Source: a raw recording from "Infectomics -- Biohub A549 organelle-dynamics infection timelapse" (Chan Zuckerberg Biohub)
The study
Live human lung adenocarcinoma cells (A549) carrying fluorescent reporters are filmed in 3D over time on Mantis, a combined label-free and light-sheet microscope, with or without virus, to follow organelles during infection. With this marker the archive lists 6 uninfected fields (well C2) and 30 fields labelled dengue virus, MOI 5 (five wells).

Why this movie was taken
It is one field of many, not chosen for what it shows. The archive labels well D2 dengue virus, MOI 5, but this is doubtful: the well may be an uninfected control. Left panel: fluorescence, green = SEC61B (endoplasmic reticulum), magenta = pAL40 (viral infection reporter). From general knowledge, not the record, such sensors are anchored in the endoplasmic reticulum and move into the nucleus when the viral protease cuts them. Right panel: label-free phase of the same field, one plane. 0.227 µm per pixel; 67 frames, 30 min apart, about 3 to 36 h after infection by the archive's timing. Fluorescence is a projection that may not span the whole cell depth, at fixed contrast with gamma 0.7; the brightest parts can saturate. Bleaching, drift and focus are uncorrected. Fields of one well can overlap.

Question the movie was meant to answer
Do the endoplasmic reticulum, the reporter's location and the cells' shape and number change over this period, and if so when and in which cells?

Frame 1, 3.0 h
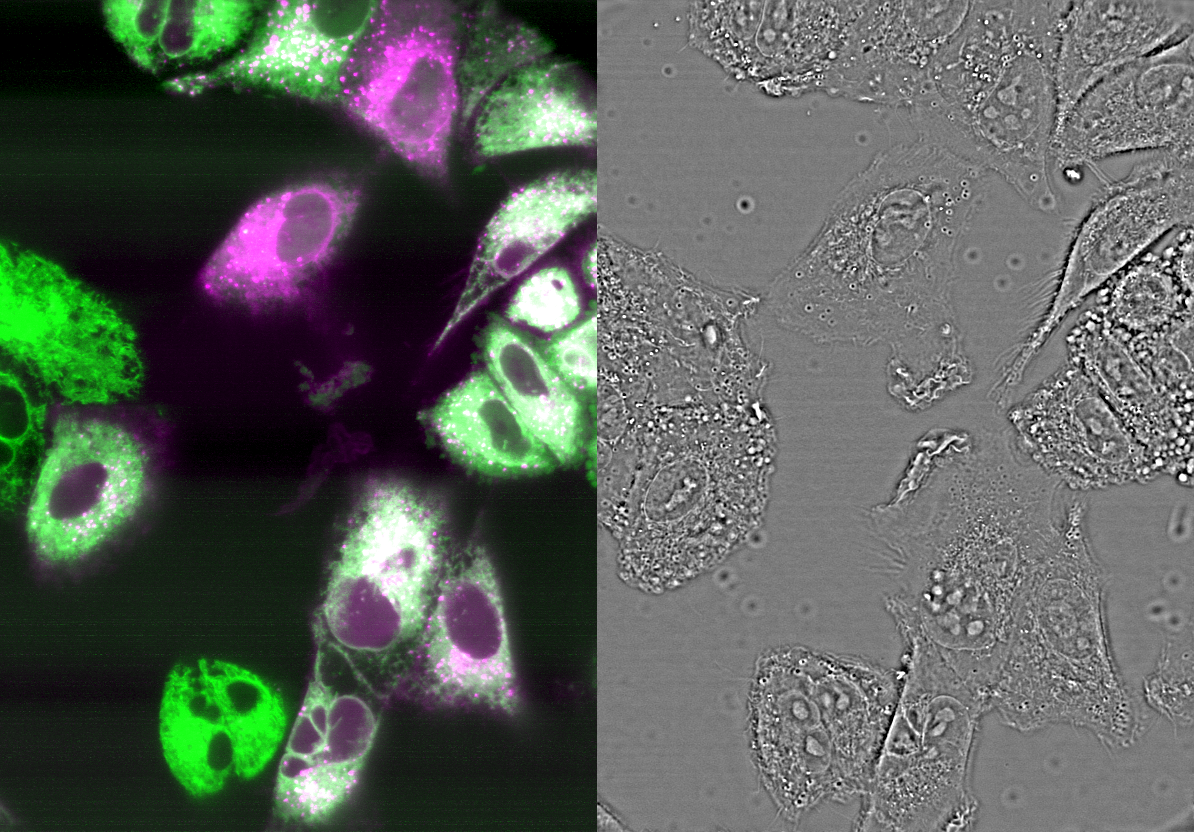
These A549 lung adenocarcinoma cells are in a pre-response or uninfected-looking state: the reporter is still mostly outside the nucleus. SEC61B, a subunit of the translocon that passes new proteins into the ER, outlines this organelle as a dense perinuclear mass continuous with the nuclear envelope and thinning to a network of tubules at the edges, clearest in the tapered cell and the neighbours below it. Dengue virus translates and replicates its genome on ER membranes, so remodelling would be expected there. pAL40 is probably tethered to the same membrane until viral protease releases it to the nucleus.

Here pAL40 fills the perinuclear cytoplasm, rims the nucleus in the cell beside the gap, and leaves nuclei dimmer. The faint nuclear signal could be out-of-focus light or a little free reporter, so each cell must serve as its own baseline. Its bright puncta are perhaps lysosomes or aggregates. Expression is uneven: some cells show almost only SEC61B, which makes them uninformative about protease, and two show mainly pAL40.

The cells are spread and attached, with ruffled edges facing each other across open substrate, suggesting motility. Several hold multiple or lobed nucleus-like compartments, an abnormality already present. Nothing here settles whether virus was added.

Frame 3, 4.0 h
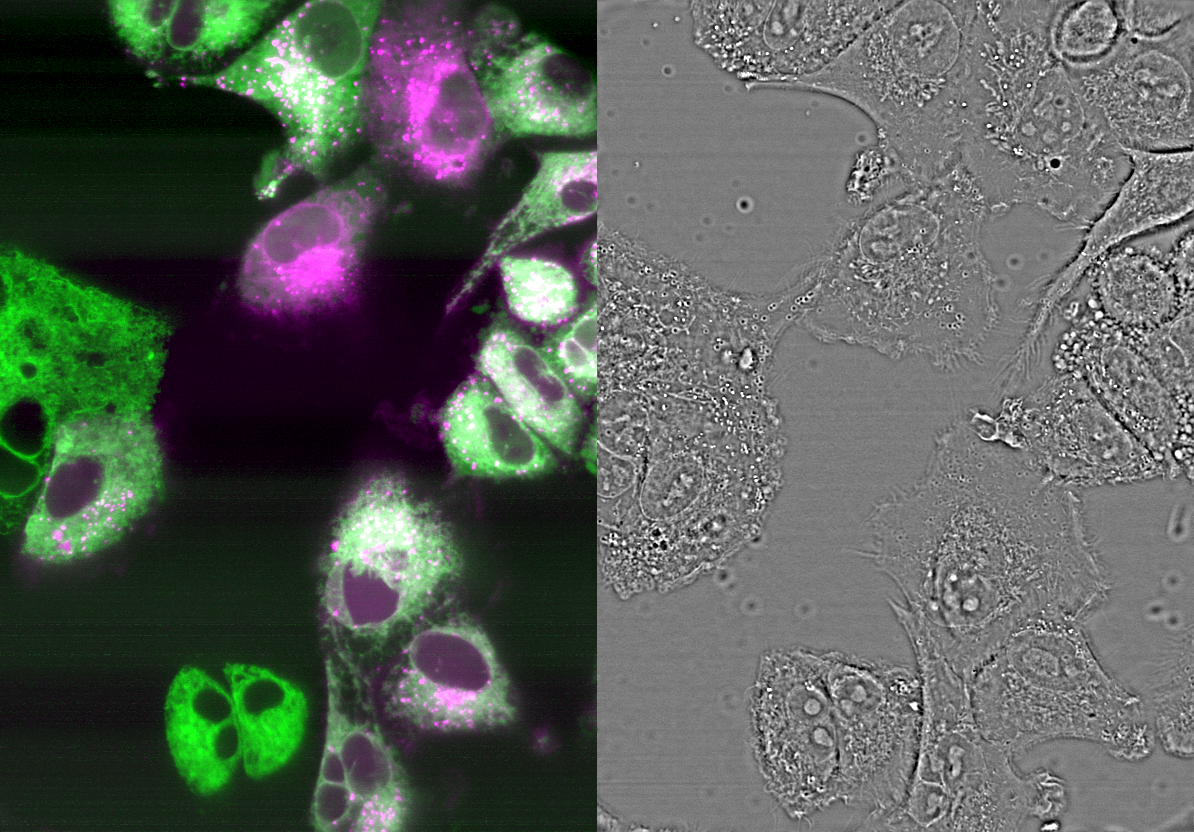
The cells are mainly migrating and reshaping, with no sign yet of a protease response: pAL40 still rims nuclei and stays stronger in the cytoplasm than inside them. The mainly pAL40 cell beside the gap loses its ruffle by 4.0 h and keeps a broad lamella. Its nucleus turns, and its dense reporter mass gathers in the nuclear indentation, probably an ER- or Golgi-rich centre repositioned by cytoskeletal forces as the cell turns. Above it, a neighbour sends out a ruffle-tipped protrusion that SEC61B-marked ER has entered by 4.0 h. The large SEC61B-only cell at the gap's far side advances while its dense ER opens into a looser network, which flattening explains without infection.

A cleft now divides the three-nucleus SEC61B-only body, so it may have been two abutting cells rather than the single multinucleate cell I implied; late division is less certain. One cell at the top edge has rounded, possibly for mitosis or detachment.

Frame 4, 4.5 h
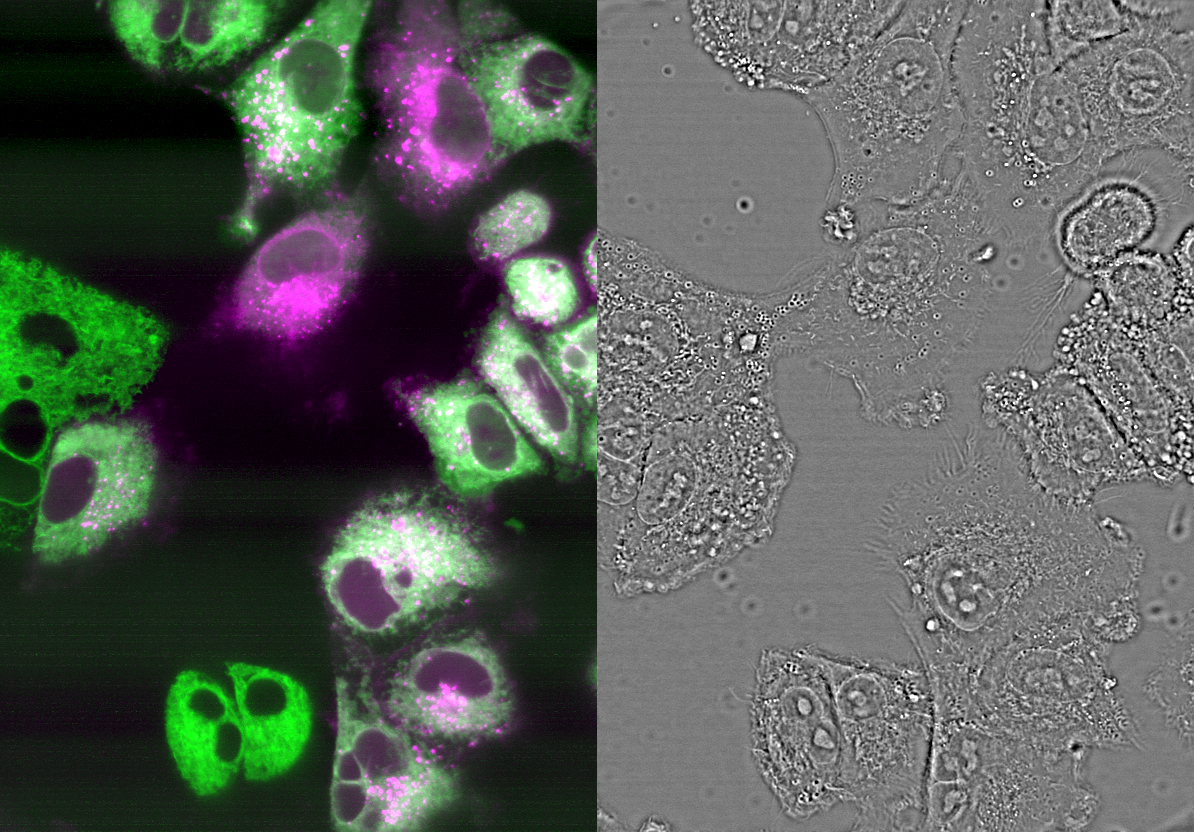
The main event is one cell letting go of its spread shape. The tapered SEC61B/pAL40 cell at the right, flat with a long tail and clear nucleus at 4.0 h, is now a compact oval, leaving fine retraction fibres radiating over the substrate it had covered. This is probably mitotic rounding, when adhesions disassemble and the cortex stiffens. Its dark nuclear area has vanished beneath fairly even signal, consistent with nuclear envelope breakdown, but overlying cytoplasm in a thicker cell could hide a nucleus. Its smooth outline makes blebbing death less likely. The pAL40 spread here therefore cannot be read as protease cleavage.

In flat cells, pAL40 still rims or surrounds darker nuclei. The mainly pAL40 cell beside the gap rebuilds a ruffle at its lower edge, and the right-hand cluster pushes a pAL40-rich ruffled lobe into the gap, while the upper neighbour's protrusion thins to a stalk. The rounded cell at the top edge seems to have flattened, weakening detachment as its explanation.

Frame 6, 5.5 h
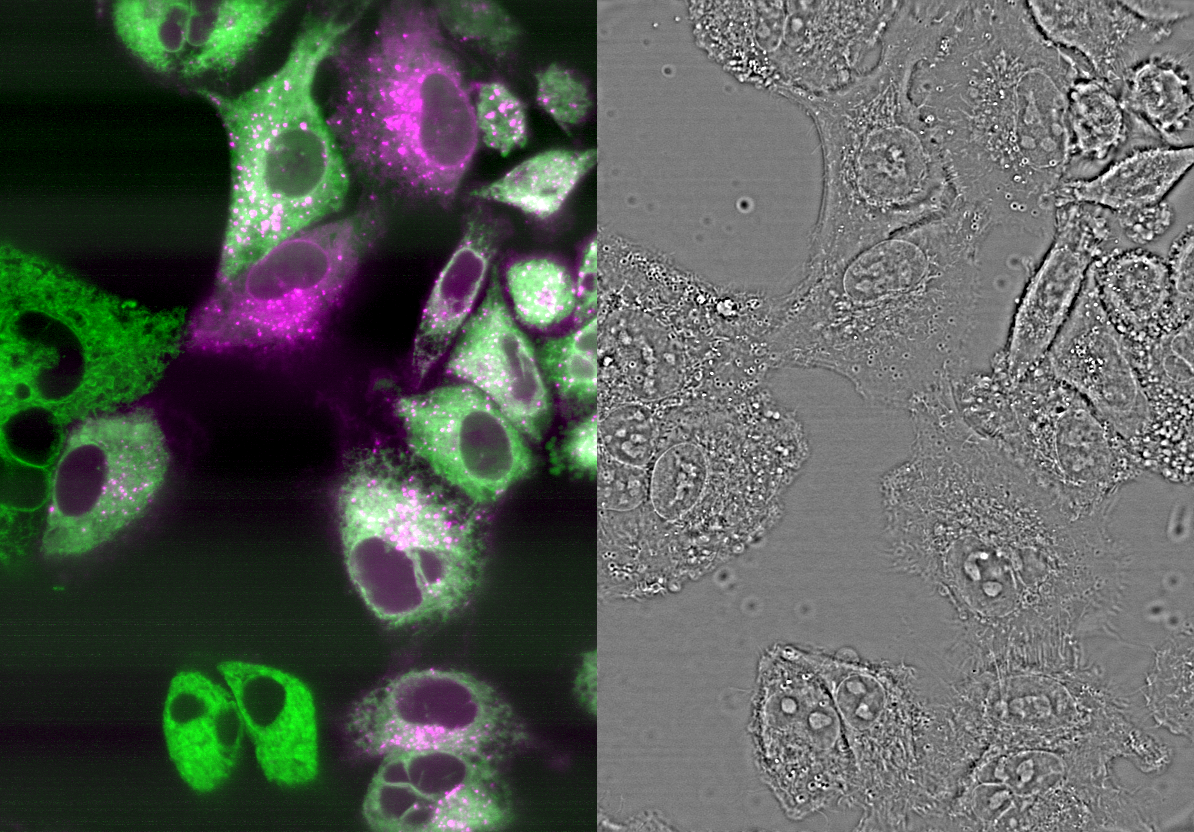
The rounded right-hand cell has probably divided. By 5.5 h its site holds two elongated cells, one stretched upward and away, the other a spindle with a clear nucleus and a network of ER at its tips. They appeared within half an hour of rounding and are re-spreading, perhaps along retraction fibres left by the parent. SEC61B and pAL40 both outline the spindle's nucleus and pAL40 is excluded from it, so the earlier even signal fits mitotic mixing rather than cleavage. The upper cell's nucleus remains unclear.

A second cell at the top right, flat with an obvious nucleus at 4.5 h, first lost that dark area and is now replaced by two small round cells, probably new daughters. A non-dividing cluster cell also lost and regained its dark nucleus, so that sign alone is weak evidence of envelope breakdown.

Beside the gap, the upper neighbour fills its stalk with cytoplasm and meets the mainly pAL40 cell. Flat cells still show no nuclear reporter shift; proliferation continues, which does not establish infection status.

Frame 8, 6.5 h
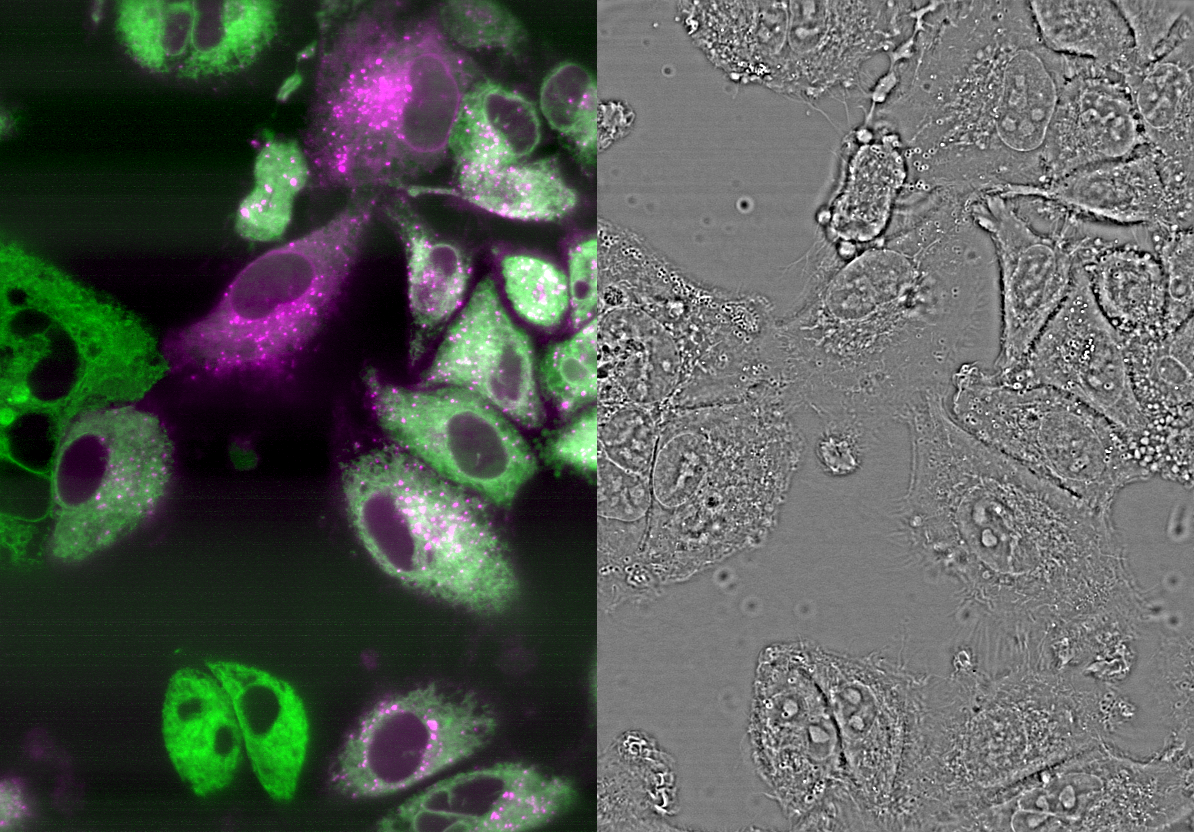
The interval is dominated by one sudden rounding and by earlier daughters returning to interphase shape. The SEC61B/pAL40 cell above the mainly pAL40 cell was still flat with a clear nucleus at 6.0 h. By 6.5 h it has pulled in to a small, waisted body trailing retraction fibres and a beaded strand, with no dark nucleus. The waist and end blebs suggest mitosis, perhaps already anaphase or cytokinesis, though abrupt retraction from injury could look similar; two re-spreading daughters would decide it.

The two round cells at the top right had flattened by 6.0 h, each with an obvious nucleus from which pAL40 is largely excluded, strengthening the case that they are daughters. The earlier pair also re-spreads: the spindle becomes triangular, and its probable sister extends a thin tail toward the mainly pAL40 cell, its nucleus still indistinct.

Other flat cells keep pAL40 mainly outside the nucleus, so protease activity remains undetected, and infection unresolved.

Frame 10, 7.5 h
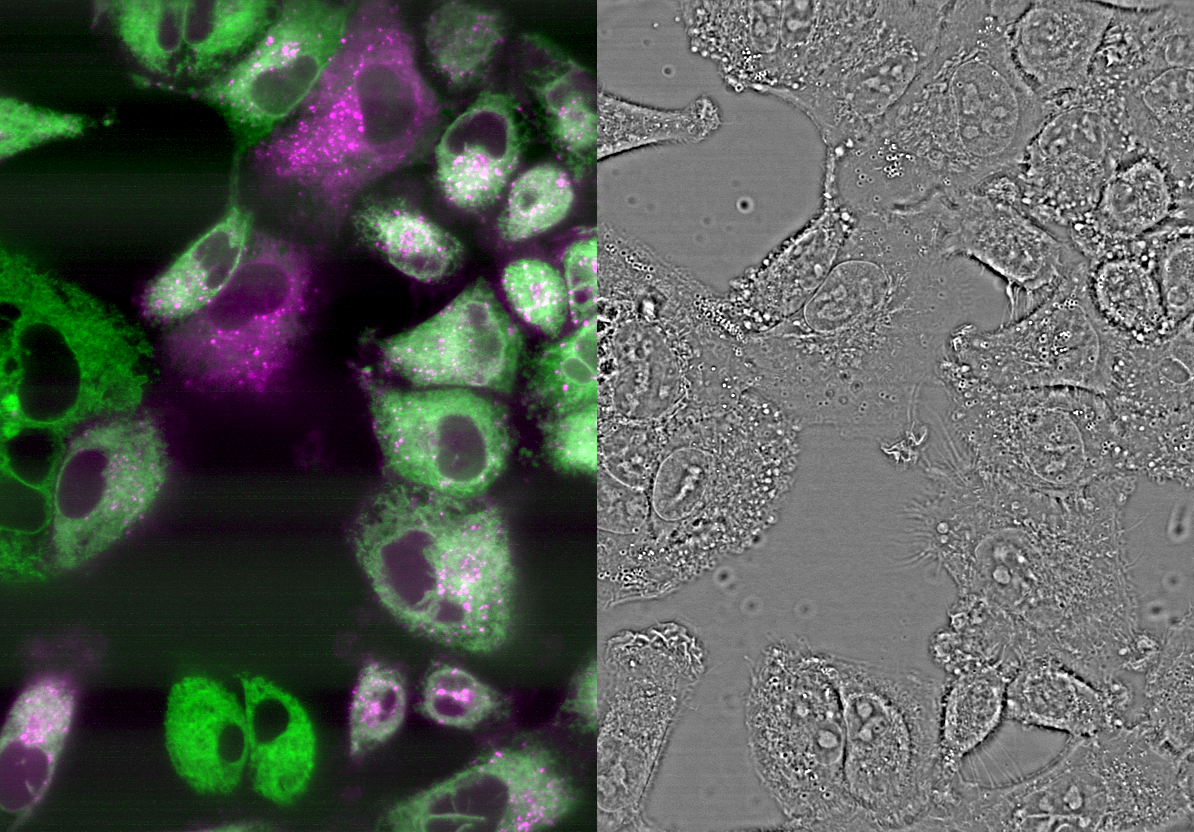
Two cells complete division, so the population is still cycling. The waisted cell above the mainly pAL40 cell gave two re-spreading daughters by 7.0 h, one against the upper neighbours and one beside the mainly pAL40 cell. Both have clear nuclei, and a SEC61B-containing strand between them thins by 7.5 h, probably a late intercellular bridge or a tether. This makes injury an unlikely cause of the earlier retraction.

The lower SEC61B/pAL40 cell, flat at 6.5 h, is round at 7.0 h with a central bar in phase, probably its metaphase plate. Both markers avoid that centre, as expected when ER is kept off chromosomes and spindle, so a dark centre need not mean an intact nucleus. By 7.5 h two small cells replace it, with retraction fibres spanning the space between them; pAL40 is concentrated near their centres, probably in membranes around re-forming nuclei.

Of the earlier pair, the tailed cell retracts into an oval, while the triangular one turns and shifts upward. Clear interphase nuclei remain pAL40-poor, giving no sign of cleavage.

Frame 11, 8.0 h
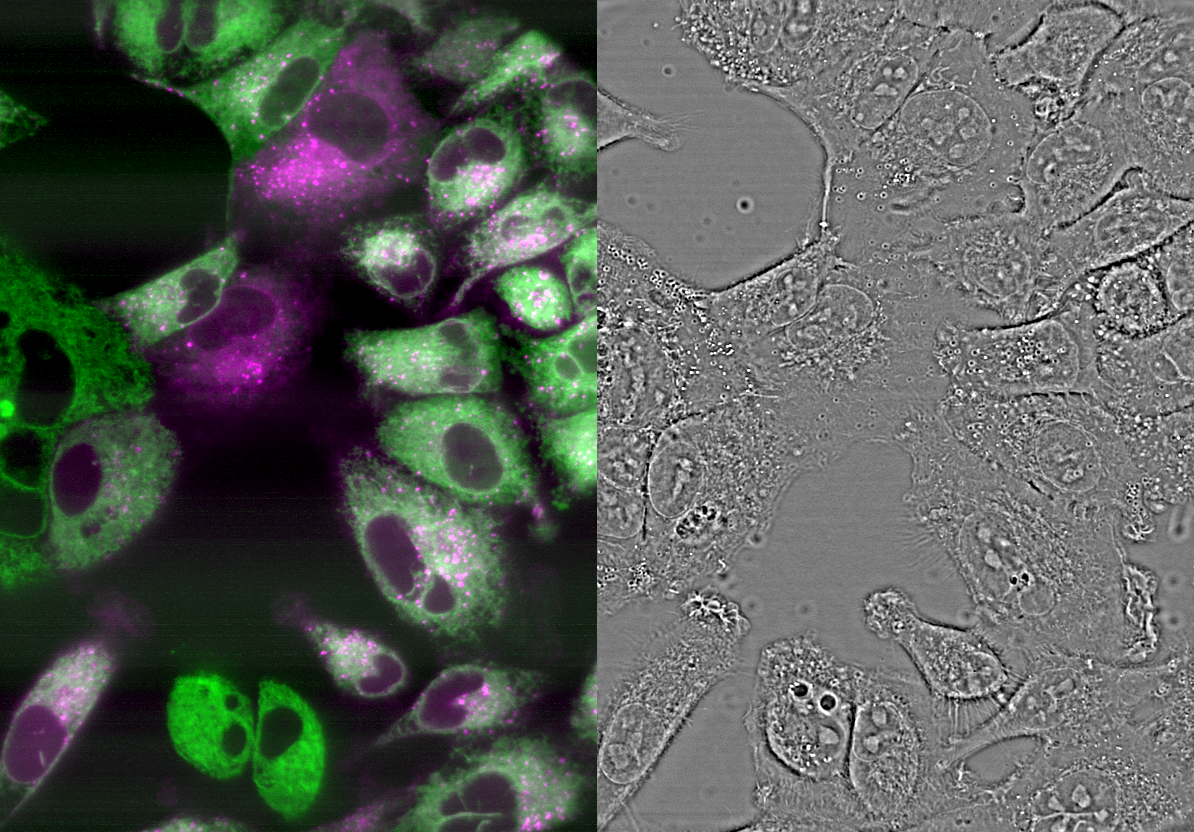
The lower division is now resolved: its two small products re-spread within half an hour into interphase-like daughters. One polarises into the gap behind a ruffled tip, while the other becomes a spindle; both have clear nuclei with pAL40 outside, densest beside the nucleus. The reporter has therefore returned to the cytoplasmic side after mitosis rather than staying nuclear, as a cleaved product might.

Both cells of the earlier right-hand pair change shape again. The formerly triangular daughter, briefly oval with an indistinct nucleus, now shows SEC61B and pAL40 rimming a clear nucleus with dense ER to one side. Its sister, the cell that had drawn in its tail to a compact oval, flattens into an elongated, tailed shape with a visible ER network, while the round cell just below stays compact.

In one of the paired SEC61B-only cells, two round vacuoles appear beside the nucleus and exclude ER. They may be macropinosomes or swollen endosomes; vacuoles alone do not indicate infection. Clear interphase nuclei still give no sign of reporter cleavage.

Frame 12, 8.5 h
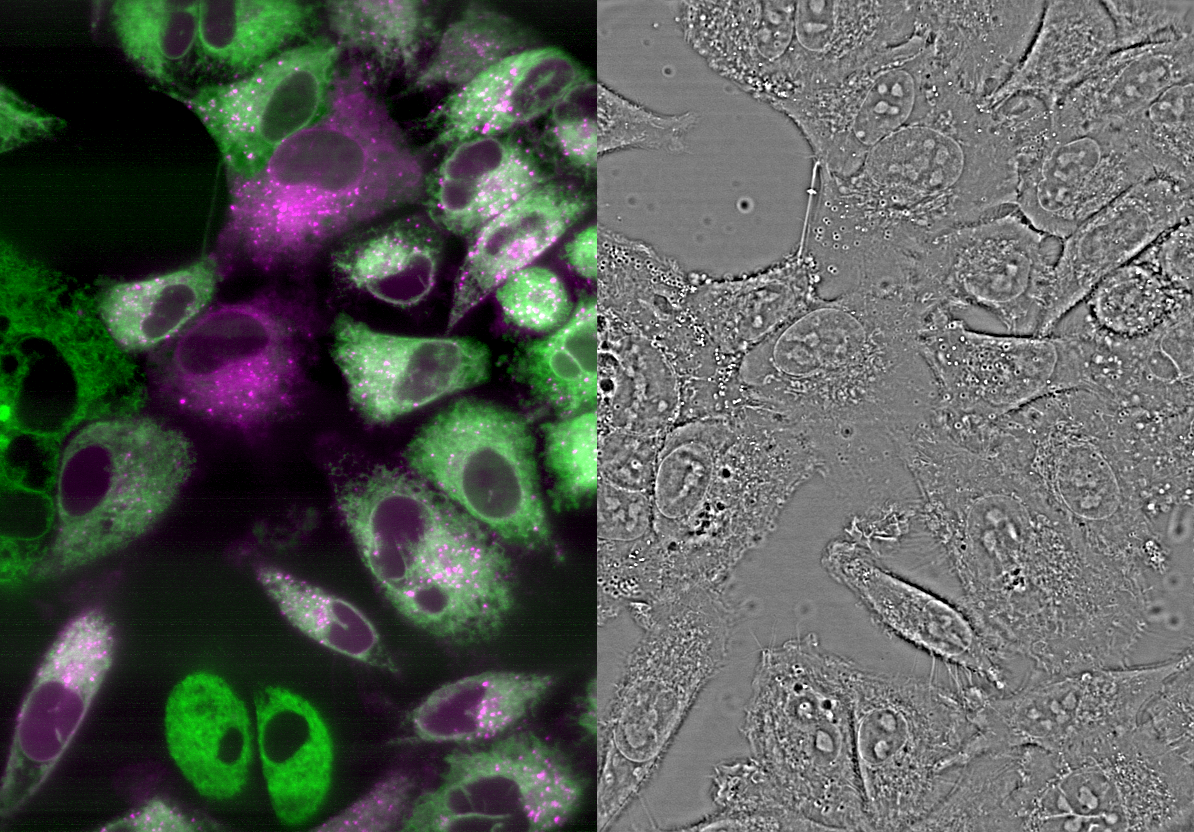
The cells are mainly pulling apart and repolarising, with no detectable protease response. The daughter beside the lower, mainly pAL40 cell draws in its pointed corner, so its connection to the upper neighbours stretches into a straight, taut thread. The small bead on it in phase could be a midbody, favouring a late cytokinetic bridge, but a beaded retraction fibre remains possible.

The mainly pAL40 cell next to it reorients its nucleus, with the dense reporter cytoplasm still on one side. The daughter that polarised into the gap advances as a narrow spindle behind its ruffle, leaving retraction fibres at its rear, which indicates directed migration.

In the paired SEC61B-only cell, the two large vacuoles shrink or disappear and ER fills most of their space. Such quick turnover fits macropinosomes better than lasting virus-induced damage. More pAL40 puncta appear in the upper neighbour, perhaps endolysosomes or a focus change; its nucleus stays reporter-poor, as do other clear nuclei.

